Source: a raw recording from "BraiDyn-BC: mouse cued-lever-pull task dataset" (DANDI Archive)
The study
Water-restricted, head-fixed mice were trained over 15 sessions to pull a lever with the right forelimb within 1 s of a tone and hold it for a water drop, while calcium activity was imaged across the dorsal cortex. Mice were also imaged at rest and, after training, under anaesthesia with sensory stimulation.

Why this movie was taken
It is one of many recordings collected to link cortex-wide activity with behaviour during learning; this excerpt was not chosen for what it shows. Awake female VGluT1-Cre::Ai162 mouse, 117 days old, training day 1. GCaMP6s in excitatory neurons reports population calcium, not single cells, through the intact skull. Olfactory bulbs are at top, visual cortex at bottom, left hemisphere on the left. Left panel: blue-excited fluorescence, fixed contrast. Right panel: blue minus violet dF/F (blood-flow correction; some vessel signal remains) against each pixel's 25th percentile, -8.6% (black) to +36.8% (white). Clip 0-59.4 s, about 0.3 s per frame (9 raw frames averaged), so faster events are blurred. Tones (0.2 s) at 3.9, 8.5, 13.2, 18.2, 23.0, 35.0, 39.9, 44.8, 50.4 and 58.7 s, all missed, no water. Lever pulled 24.4-31.1, 46.1-46.6, 53.7-54.3, 54.6-54.8, 55.3-55.5 s; licking in many bouts between 4.1 and 49.6 s. Spatial scale not recorded.

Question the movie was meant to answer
How does activity across the dorsal cortex relate in time and place to tones, lever pulls, licking and body movement early in training?

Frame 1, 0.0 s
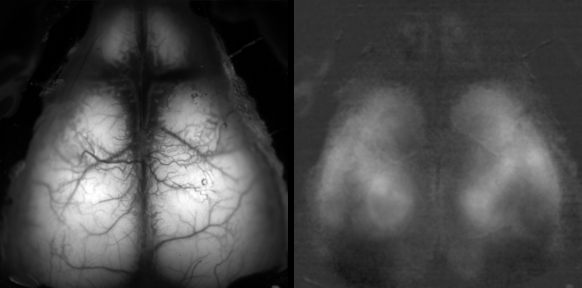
The system is the dorsal cortex of an awake, head-fixed mouse: paired motor areas in front, somatosensory maps of limbs, trunk, whiskers and face beside and behind them, retrosplenial cortex along the midline and visual cortex at the back. When excitatory neurons fire, calcium enters and GCaMP6s brightens, so each point pools many cell bodies and much neuropil, with a slow decay after each burst. Thalamic input, local recurrence and callosal axons linking the hemispheres normally make such activity broad and often mirrored. The experiment asks what tones, pulls and licks add to these patterns in a novice that has not yet learned what the tone predicts.

The cortex is already active, although the first tone, lick and pull are still seconds away. Excitatory populations are raised on both sides in frontal motor cortex, along the lateral somatosensory strip and in a rounded posterior-medial patch, probably trunk and hindlimb cortex. Retrosplenial cortex stays near baseline, and visual cortex lies at or below it. The pattern favours sensorimotor areas, yet the load sensor registers almost no body movement around this time (0.1 of the session average), so face movement, a movement that ended before the clip, or aroused spontaneous activity are the likelier drivers. This single frame cannot separate them, nor show whether the signal is rising or decaying.

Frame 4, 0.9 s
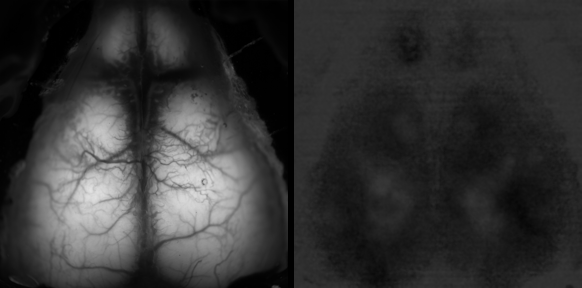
The sensorimotor burst was ending: within 0.9 s excitatory populations on both sides fall to, or slightly below, their low-activity baseline, which answers the earlier question of whether the signal was rising or decaying. The areas let go in sequence. Medial frontal motor cortex drops first, losing most of its signal by 0.3 s, while the lateral somatosensory strip keeps more than half of its own and reaches baseline only at about 0.6-0.9 s. The posterior-medial patch, probably trunk and hindlimb cortex, ends no higher than baseline but stays less depressed than the cortex around it. Firing has probably dropped sharply, leaving calcium to be pumped out and GCaMP6s to release it. The staggered order could mean that motor drive stopped before body-sensory input, but it could equally reflect different starting levels.

The olfactory bulbs brighten briefly at 0.3 s, then dip, mainly on the left, perhaps with a sniff. No tone, lick or pull marks this switch-off and the body is almost still, so it reflects internal state, face movement or the tail of something earlier. The slight undershoot may be partly residual blood signal.

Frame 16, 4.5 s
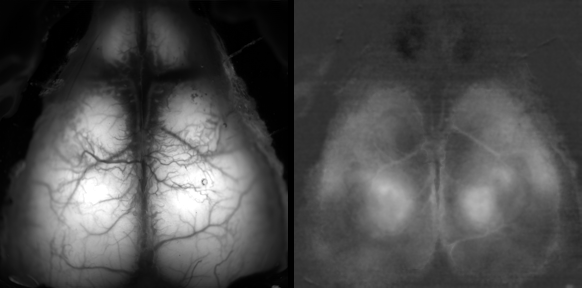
The cortex switches abruptly from quiet to broad, two-sided activation around the first tone (3.9 s) and the first licks (from 4.1 s). At 3.9 s excitatory populations are still at or below baseline, but by 4.2-4.5 s calcium is raised across most of both hemispheres. The strongest rise is in the posterior-medial patches, probably trunk and hindlimb cortex, followed by lateral somatosensory and anterolateral frontal cortex. Medial frontal and visual cortex rise less. The tone may have startled or aroused this novice into moving, with licking adding mouth-related activity at the front and side; body movement does pick up in these seconds, from 0.3 to 1.1 of the session average, which fits the trunk-hindlimb peak. Tone and licks are too close together to separate here. Bright vessel outlines warn that brain motion or blood adds to the signal.

The preceding lull was not silent: around 2.1 s and again at 3.0 s, with the body nearly still, frontal motor cortex and a lateral zone, probably whisker barrel cortex, rose weakly together without the posterior-medial patches, then faded. Whisking could pair them, so these areas can be recruited in different combinations even without a scored event.

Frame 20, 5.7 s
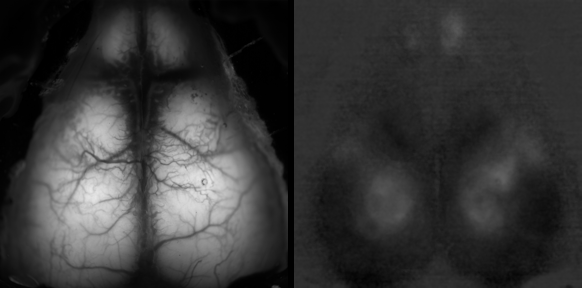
The cortex-wide burst peaks and then shuts down within about a second, while the mouse makes no pull and misses the tone. The posterior-medial patches, probably trunk and hindlimb cortex, peak near 4.8 s. On the right, activity extends forward and sideways from the patch, perhaps into forelimb cortex, so the response is not fully mirrored. The vessel outlines fade by 4.8-5.1 s while these patches stay bright, which makes excitatory activity, rather than motion or blood alone, their likelier source.

Frontal motor cortex fades first, reaching baseline by 5.4 s, and the patches and a right-sided limb-cortex band outlast it, as in the opening burst. Body-sensory input may outlast motor drive, but these were also the most active areas. Posterior-lateral cortex falls below baseline by 5.7 s; such a fast undershoot probably includes uncorrected blood inflow.

The olfactory bulbs do the opposite, rising from 4.8 s, more on the right, perhaps with sniffing.

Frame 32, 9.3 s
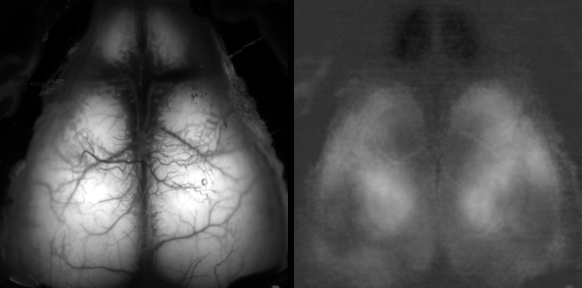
The cortex sinks into a deep trough after the burst, then activates broadly again around the second tone. The trunk-hindlimb patches stay faintly active to 6.3 s and collapse by 6.6-6.9 s. Most of both hemispheres then falls below baseline, deepest in posterior cortex at 7.5 s. Firing has probably fallen, and the body is nearly still (0.3 of the session average), but a dip this broad, 2-3 s after the peak, also fits delayed blood inflow that the correction did not fully remove.

Frontal cortex recovers first and is slightly raised by 8.1 s, before the tone at 8.5 s, so the tone did not start that recovery. Between 8.7 and 9.3 s, however, calcium jumps on both sides in the patches, lateral somatosensory strip and anterolateral frontal cortex, with a smaller rise in medial frontal cortex. This repeats the first response and strengthens a link to the tone. The jump begins at about the time of a short lick bout (8.8-9.0 s) and outlasts it, while body movement stays below average (0.7), so arousal or a small, partly facial movement is a better fit than a vigorous one.

The olfactory bulbs stay low meanwhile, so their signal is not simply following the cortex.

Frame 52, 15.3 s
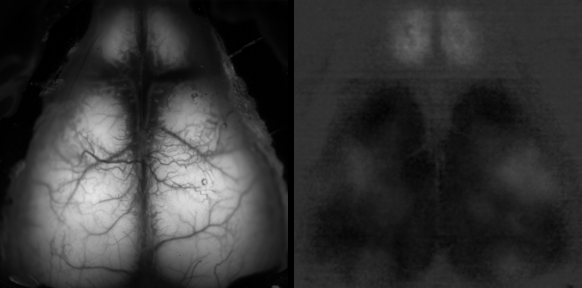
The cortex shuts down the tone-time burst by 10.2 s, then builds a stronger, longer activation with a different centre and no tone. The trunk-hindlimb patches lead at 10.8 s, but by 11.4 s excitatory populations in lateral somatosensory cortex, probably forelimb or face areas, overtake them. They plateau from about 11.7 s, more strongly on the right, where a small curved strip further back, probably parietal or rostrolateral visual cortex between the barrel field and visual cortex, also joins. A lick bout (11.6-14.3 s) spans the plateau and the decline follows its end, so tongue, jaw or paw activity that accompanies licking is a strong candidate. The rise starts slightly before the first lick contact, and the right bias suggests that some left-sided limb or face movement adds to it. Left visual cortex joins at 11.7 s and the right by 12.3 s, suggesting a broader arousal component.

The third tone, at 13.2 s, falls on this high state, and no fresh burst is seen: activity is lower at 14.4 s and mostly below baseline by 15.3 s, deepest frontally, with only faint lateral activity. This weakens the earlier tone link, though the response may depend on prior state. The undershoot probably again includes some blood signal.

The olfactory bulbs rise by 12.3 s and outlast the cortical collapse, perhaps reflecting continued sniffing.

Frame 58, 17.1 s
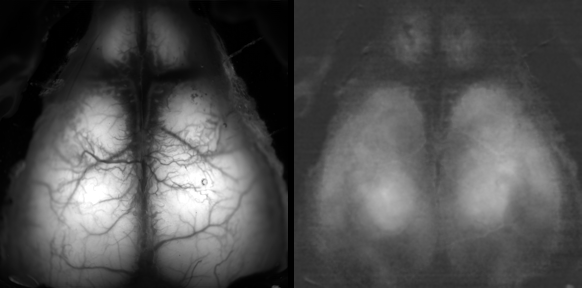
The cortex completes its shutdown, then ignites front to back with no tone or pull. The last lateral somatosensory activity drains away by 15.9 s, and most of both hemispheres stays below baseline until 16.2 s, with anterolateral frontal cortex lower than in the earlier troughs; this again probably combines reduced firing with residual blood signal. The olfactory bulbs also fall to near baseline by 15.9 s, ending their outlasting rise.

At 16.5 s medial frontal motor cortex lifts first on both sides. By 16.8 s the lateral strip and the trunk-hindlimb patches have joined, and by 17.1 s the patches dominate, with the right one extending forward and sideways. A wedge of cortex between patch and strip, perhaps whisker cortex, lags. Motor drive followed by body-sensory feedback would fit this order, as would arousal spreading through connected areas.

The pattern resembles the first two tone-time bursts, yet the next tone is a second away, so the tone is not needed for it. Licking begins at 16.8 s, just after the frontal rise, and body movement is well above average (1.7), which favours a self-initiated movement that includes licking.

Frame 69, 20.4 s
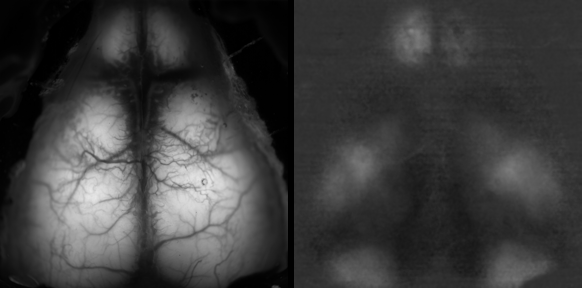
The cortex hands its activity from trunk-hindlimb areas to the lateral somatosensory maps, then shuts down, leaving a few separate islands. The already rising burst broadens by 17.7 s. By 18.3 s, around the fourth tone (18.2 s), the posterior-medial patches have eased, more on the left, while the far lateral cortex flares on both sides, more strongly on the right. The lagging wedge fills on the right, and small frontal foci light up on both sides. Whisking could explain this pairing of probable barrel and whisker motor areas. The lateral flare was already climbing at 17.7 s, so the tone did not start it, though a small auditory contribution near the lateral edge cannot be excluded.

By 19.8 s the lateral activity has contracted to probable forelimb or face cortex. It stays level while the mouse licks (16.8-19.9 s) and halves by 20.4 s, so licking or a movement that goes with it probably sustains this focus. Visual cortex, modestly raised since 17.7 s, remains so on both sides as midline and other posterior areas sink below baseline, so it is not simply following the burst. Its trigger is unknown. The left olfactory bulb stays active as the right fades, so the bulbs are not tightly coupled.

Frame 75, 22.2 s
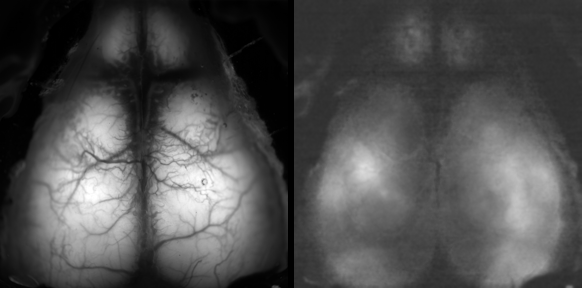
The cortex bottoms out and then starts a new burst centred on the lateral body maps, with no tone or pull. At 21.0 s calcium is lowest in anterolateral frontal and posterior-lateral cortex, while visual cortex stays raised on both sides. Visual activity therefore persists through a sensorimotor shutdown, strengthening the view that it has its own drive.

By 21.3 s most areas are back near baseline, just as a new lick bout begins (21.2-24.3 s); midline vessel outlines suggest that motion or blood contributes to this abrupt recovery. Excitatory populations then build from 21.6 s in different shapes on the two sides: a compact focus, probably forelimb cortex, on the left, and a long curved strip on the right that runs from limb cortex back towards parietal or rostrolateral visual cortex. The trunk-hindlimb patches and medial frontal cortex rise less, so this burst does not repeat the earlier front-to-back sequence. Licking gives a ready cause for the lateral activity on both sides; right-paw movement could add the left focus, but paw movement off the lever is not scored. The next tone and pull come later.

The left olfactory bulb fades as the right recovers, and they nearly match by 22.2 s.

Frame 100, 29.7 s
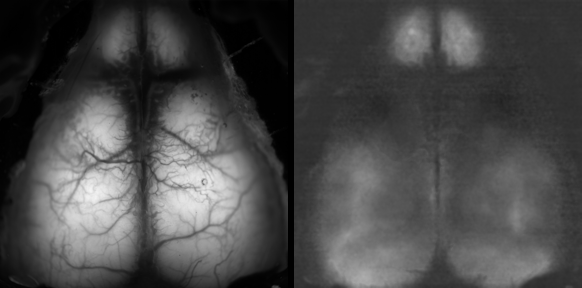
The cortex moves from limb-centred activity around the first scored pull to a posterior, visual-dominated state while the lever stays displaced. The lateral burst is weaker by 23.1 s, as the 23.0 s tone sounds during licking; only a slight rebound across both hemispheres follows at 23.4 s, so this tone evokes no obvious broad response. At 24.6 s, just after pull onset, excitatory populations in both trunk-hindlimb patches jump, along with a slightly stronger left forelimb band and faint medial frontal foci. The left bias fits right-paw use, but that focus preceded the pull by 2 s, so it may reflect earlier paw movement or posture.

By 25.8 s anterolateral frontal cortex dips below baseline while the patches remain raised; holding evidently does not require sustained high activity in front. Visual cortex and the olfactory bulbs then rise strongly by 27.3 s. Visual activity peaks around 28.2-28.5 s, spreading into left posterior-lateral cortex; both have declined by 29.7 s, before release, but remain well above baseline. Body movement is among the strongest in the clip from 24 to 28 s (2.1-2.3 times average), so movement with arousal and sniffing could link them, though vessel outlines suggest some motion or blood signal.

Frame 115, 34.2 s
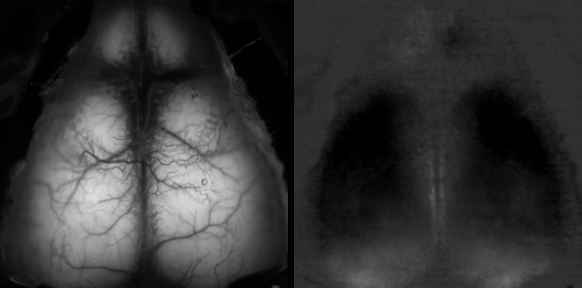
The cortex shuts down around lever release (31.1 s), then produces a broad burst with no tone or scored pull before falling into a deeper trough. Frontal cortex is already below baseline at 30.6 s, with activity left in lateral body maps and visual cortex. By 31.2 s most of that has drained away, so no clear motor burst marks release; letting go may need little cortical drive, though a brief signal could be blurred out.

Lateral populations recover by 31.8 s. At 32.7 s calcium is raised across both hemispheres, most strongly in right posterior-lateral cortex, probably barrel cortex with the parietal or rostrolateral strip behind it, and in visual cortex. The mouse licks from 30.6 to 33.1 s: the burst ends just after the licks do, but cortex was near baseline during the first second of licking, so licking alone does not set the level. Arousal and raised body movement (1.4) probably contribute. The right strip and visual cortex outlast the collapse at 33.6 s. By 34.2 s anterolateral cortex is deeply suppressed, probably through reduced firing plus residual blood signal, while visual cortex stays faintly raised.

The olfactory bulbs decline gradually through the cortical swings, reaching about baseline only by 34.2 s, again showing separate control.

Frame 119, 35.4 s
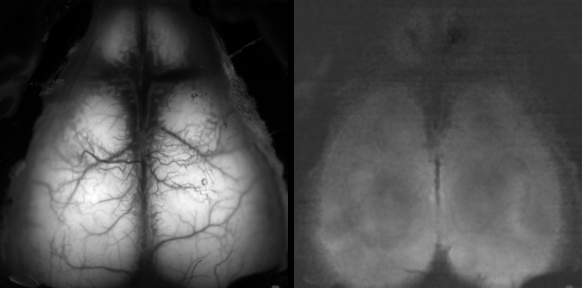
The cortex switches from a midline-posterior state to almost uniform activation around the sixth tone (35.0 s). The anterolateral trough first deepens on both sides by 34.5 s while visual cortex rises. By 34.8 s excitatory populations in retrosplenial and medial frontal cortex have joined it, and at 35.1 s this midline band is still strengthening as the lateral trough lifts. Midline and posterior areas may here be acting as one network that opposes lateral sensorimotor cortex, a plausible state shift but a guess from one episode. It began before the tone, so the tone did not trigger it.

By 35.4 s calcium is raised across both hemispheres, the abrupt step coming just after the tone and with the start of a long lick bout (from 35.2 s). The tone may have aroused the mouse, but the lateral recovery was already under way. The trunk-hindlimb patches are now relatively weak, unlike in the first two tone-time bursts, while right posterior-lateral cortex, perhaps parietal or rostrolateral visual cortex, stands out slightly. So broad a swing may include residual blood signal.

The olfactory bulbs dip at 34.8-35.1 s, more on the right, then partly recover.

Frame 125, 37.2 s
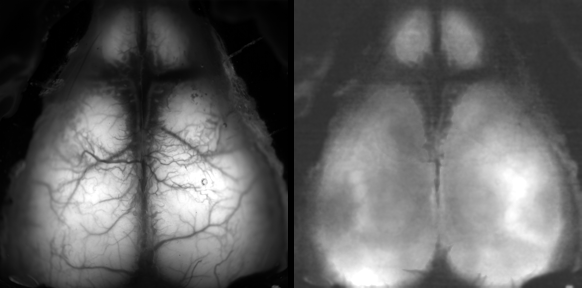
The near-uniform activation resolves into a lateralised burst, then a second wave recruits posterior cortex, with no pull and the tone missed. By 36.0 s excitatory populations peak in lateral somatosensory cortex on both sides, with frontal cortex raised less. Midline and posterior areas then ebb and the left side weakens by 36.6 s, while a right-sided focus, probably forelimb or face cortex, persists. The mouse licks throughout and moves strongly (twice average), so licking with extra left-sided limb or face movement could explain this.

From 36.9 s activity rises again: the right focus extends into the curved strip behind it, and visual cortex flares on both sides, with the brightest spot on the left. A fainter strip on the left similarly borders a less active lateral zone. That zone lies where the whisker barrel field should be, so the strip is probably neighbouring parietal or rostrolateral visual cortex, which in mice lies between visual and somatosensory cortex and receives from both (PMC12436497). The trunk-hindlimb patches stay relatively weak.

The olfactory bulbs reverse their dip after 35.7 s and rise strongly on both sides by 36.6 s, before the visual peak. This repeats the bulb-visual pairing of 27.3 s, fitting arousal with sniffing, now without sensorimotor quiet.

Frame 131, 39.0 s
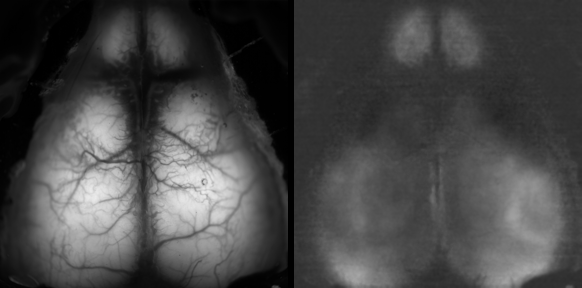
The second wave peaks in the body maps, spreads to the left hemisphere and then shuts down front to back, with no tone or pull. On the right, excitatory populations concentrate at 37.5-37.8 s into two strong foci, probably forelimb cortex and the curved strip behind it, while the left visual flare eases. By 38.1 s left lateral somatosensory cortex has joined, and the less active zone beside each strip is filling. If those zones are barrel cortex, whisker input may be arriving late; callosal spread or movement becoming bilateral could also explain it. Midline vessel outlines also brighten then, so motion or blood may contribute.

The right forelimb focus fades by 38.4 s, but the strip outlasts it. By 39.0 s anterolateral frontal cortex is below baseline, while right posterior-lateral and visual cortex stay modestly active. Sensory activity again outlasts frontal drive, although the frontal dip may include blood signal. Licking continues through this whole shutdown (to 40.2 s), so licking by itself does not hold the body maps up.

The olfactory bulbs fall sharply from 38.1 s, before the main cortical collapse, then hold about level through it, so the two remain separable.

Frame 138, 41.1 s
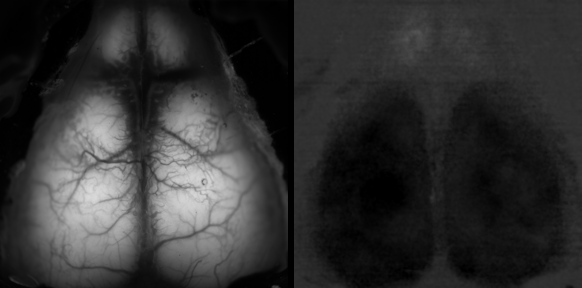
The cortex completes its shutdown, rises briefly around the seventh tone (39.9 s), then plunges into a trough across both hemispheres, with no pull. Anterolateral frontal cortex falls deepest by 39.3-39.6 s as the right strip and visual cortex fade. By 40.2 s calcium is modestly raised almost everywhere, more on the right. The tone may have aroused the mouse, but the left trunk-hindlimb patch, prominent in the first two tone-time bursts, now lags. A near-uniform rise at 40.5 s that also reveals the skull edges suggests motion or blood signal. A small right focus, perhaps limb cortex, and the strip's lateral end stand out locally, so excitatory activity there is more likely.

By 41.1 s even visual cortex is well below baseline. A drop this fast outpaces typical GCaMP6s decay, so reduced firing probably combines with uncorrected blood signal. The olfactory bulbs now rise and fall with the cortex, unlike earlier, perhaps through shared arousal or the same artefact.

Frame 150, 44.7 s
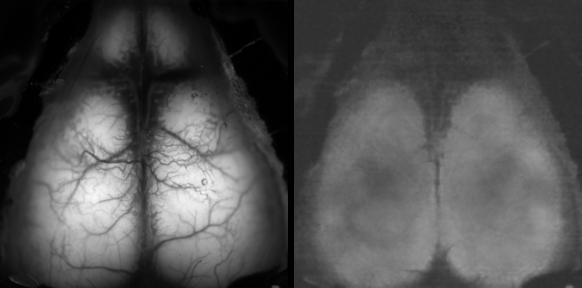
The cortex leaves its global trough by splitting into active and suppressed networks, then becomes almost uniformly raised around the eighth tone (44.8 s). By 41.7 s excitatory populations recover in medial frontal cortex, more on the left, in a left posterior-lateral focus and faintly in retrosplenial cortex, while limb and trunk areas stay below baseline. At 42.6 s frontal motor cortex and the lateral foci step up together on both sides, and they persist to 44.1 s, when the right focus strengthens. The foci are probably barrel cortex. The mouse is not licking (none between 40.2 and 45.4 s) and its body is quiet (0.5 of average from 42 to 44 s), so whisking without much limb movement could explain the pairing, though whisking is unscored.

By 44.7 s limb and trunk cortex has also risen. Averaging cannot place this jump before or after the tone. Skull edges become visible, so motion or blood adds something, but the signal off the brain rises far less than that over cortex, leaving excitatory activity the main source.

The olfactory bulbs, which fell with the cortex to near baseline, sink below it from 41.7 to 44.1 s as frontal cortex activates.

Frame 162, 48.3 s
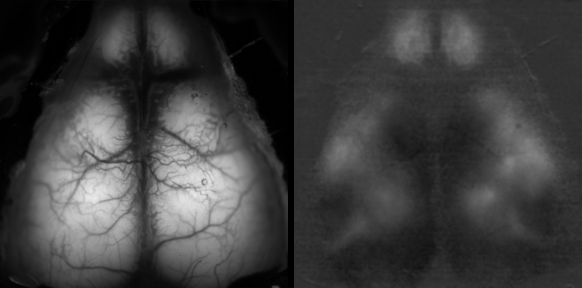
The cortex reorganises a tone-time surge into body-map activity around a brief pull (46.1-46.6 s), then shuts down from the midline and back. Calcium climbs across both hemispheres by 45.3 s, just after the 44.8 s tone, so arousal by the tone is possible. By 45.9 s the right curved strip and visual cortex, especially left, dominate. The trunk-hindlimb patches are already high before the pull but stand out by 46.5 s and peak around 47.1 s, as medial frontal cortex falls. The first pull also involved these patches, fitting postural feedback. Anterolateral frontal cortex is only weakly raised at 46.5 s, then surges on both sides at 47.1-47.4 s, starting just before a lick bout (47.4-48.4 s) and fading during it. That fits tongue-jaw motor drive: in trained mice, neurons in anterolateral and tongue-jaw motor cortex change firing in the 200 ms before a lick (PMC8285666).

Paired lateral zones, probable barrel cortex, drop selectively from 45.9 s, so whisker input may have paused; the adjoining strips stay active, which sets them apart from whisker cortex.

The olfactory bulbs again rise with visual cortex to 46.2 s, dip by 47.1 s, and brighten again by 48.3 s as posterior cortex falls below baseline, so their coupling is loose.

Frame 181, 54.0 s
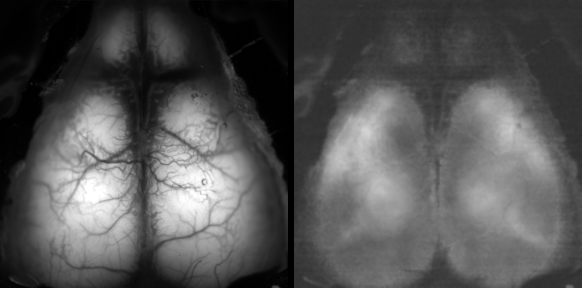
The cortex passes from a visual-weighted state through a lull into a strong body-map burst during the second brief pull (53.7-54.3 s). The earlier body-map activity is nearly gone by 49.2 s, leaving a small right trunk-hindlimb focus. Just after the 50.4 s tone, at 50.7 s, both hemispheres rise slightly; by 51.0 s only posterior cortex stays raised, most strongly left visual cortex, while frontal cortex is back near baseline. Tone-evoked arousal is possible.

By 53.1 s, before the pull, medial frontal motor cortex and the paired lateral zones rise together, more on the right. This supports whisker motor and barrel cortex, perhaps whisking before the reach. At 53.4-53.7 s anterolateral frontal cortex rises on both sides and probable forelimb cortex rises about twice as high on the left, as right-paw use predicts. By 54.0 s the trunk-hindlimb patches have joined about equally on both sides while the lateral zones lag, so the pull starts one-sided in limb cortex and quickly becomes bilateral. Licking had ended by 49.6 s, so it cannot explain this burst, though visible skull edges suggest added motion signal.

The olfactory bulbs again rise with visual cortex, then fall below baseline as medial frontal cortex activates, and recover during the pull.

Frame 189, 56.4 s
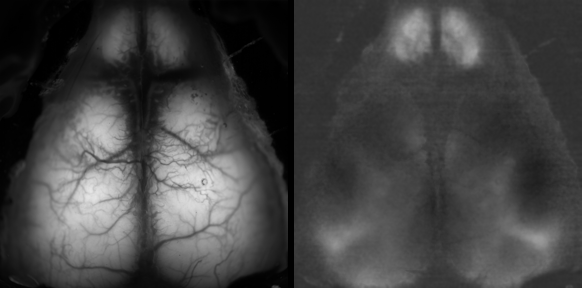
The cortex shifts from frontal and forelimb activity to trunk-hindlimb and posterior sensory areas as the mouse makes two more brief pulls, then largely shuts down. Anterolateral frontal populations are still strong at 54.3 s but have fallen to about a third of their peak by 54.9 s, and neither later pull (54.6-54.8, 55.3-55.5 s) brings a new frontal burst at this time resolution. The trunk-hindlimb patches stay high to 55.5 s. Body movement over 54-56 s is the strongest in the clip (2.5 times average), so trunk and postural feedback is a good explanation. The left bias has gone: the right patch extends forward, probably into limb cortex, and the right strip is strongest.

Visual cortex, especially left, peaks around 55.2-55.5 s. By 56.1 s the patches have fallen to less than half, and by 56.4 s the paired lateral zones, probable barrel cortex, dip below baseline. The strips persist on both sides, favouring parietal or higher visual cortex over whisker cortex, with faint medial frontal foci.

The olfactory bulbs rise strongly by 54.9 s and outlast the collapse, perhaps with sniffing, so their signal does not depend on ongoing cortical activation.

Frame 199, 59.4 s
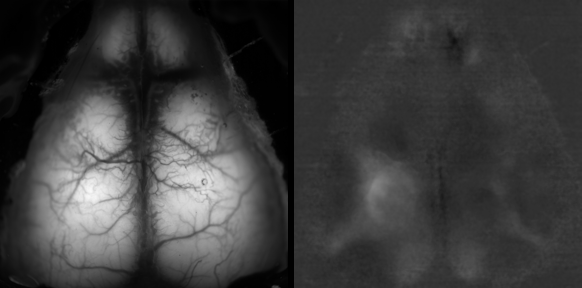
The cortex runs through one more two-sided burst without a tone, pull or lick, then answers the last tone (58.7 s) with a weak two-sided rise that lasts only in the left trunk-hindlimb patch. The probable barrel zones reach their lowest level at 56.7-57.0 s. By 57.3 s calcium is up across both hemispheres, though midline vessel outlines suggest some motion or blood signal. By 57.9 s the trunk-hindlimb patches and adjoining strips stand out while medial frontal cortex ebbs, fitting body movement, which is still above average (1.2). Anterolateral cortex dips slightly below baseline by 58.5 s, while the left patch and strip stay a little above the right.

Just after the tone, at 58.8 s, the cortex remains low. At 59.1 s both hemispheres rise by about 4%, with both patches up and the left higher. By 59.4 s everything else has dropped back and the left patch, strongest along its lateral edge, remains, with faint medial visual activity on both sides. Right trunk or hindlimb movement could sustain it; callosal links evidently need not mirror it. Each of the seven tones that met a quiet cortex was followed within about 0.7 s by a broad rise, the three that met an active one by none as large, so the novice's tone response seems to depend on state.

The olfactory bulbs fade as the burst begins, again showing separate control.

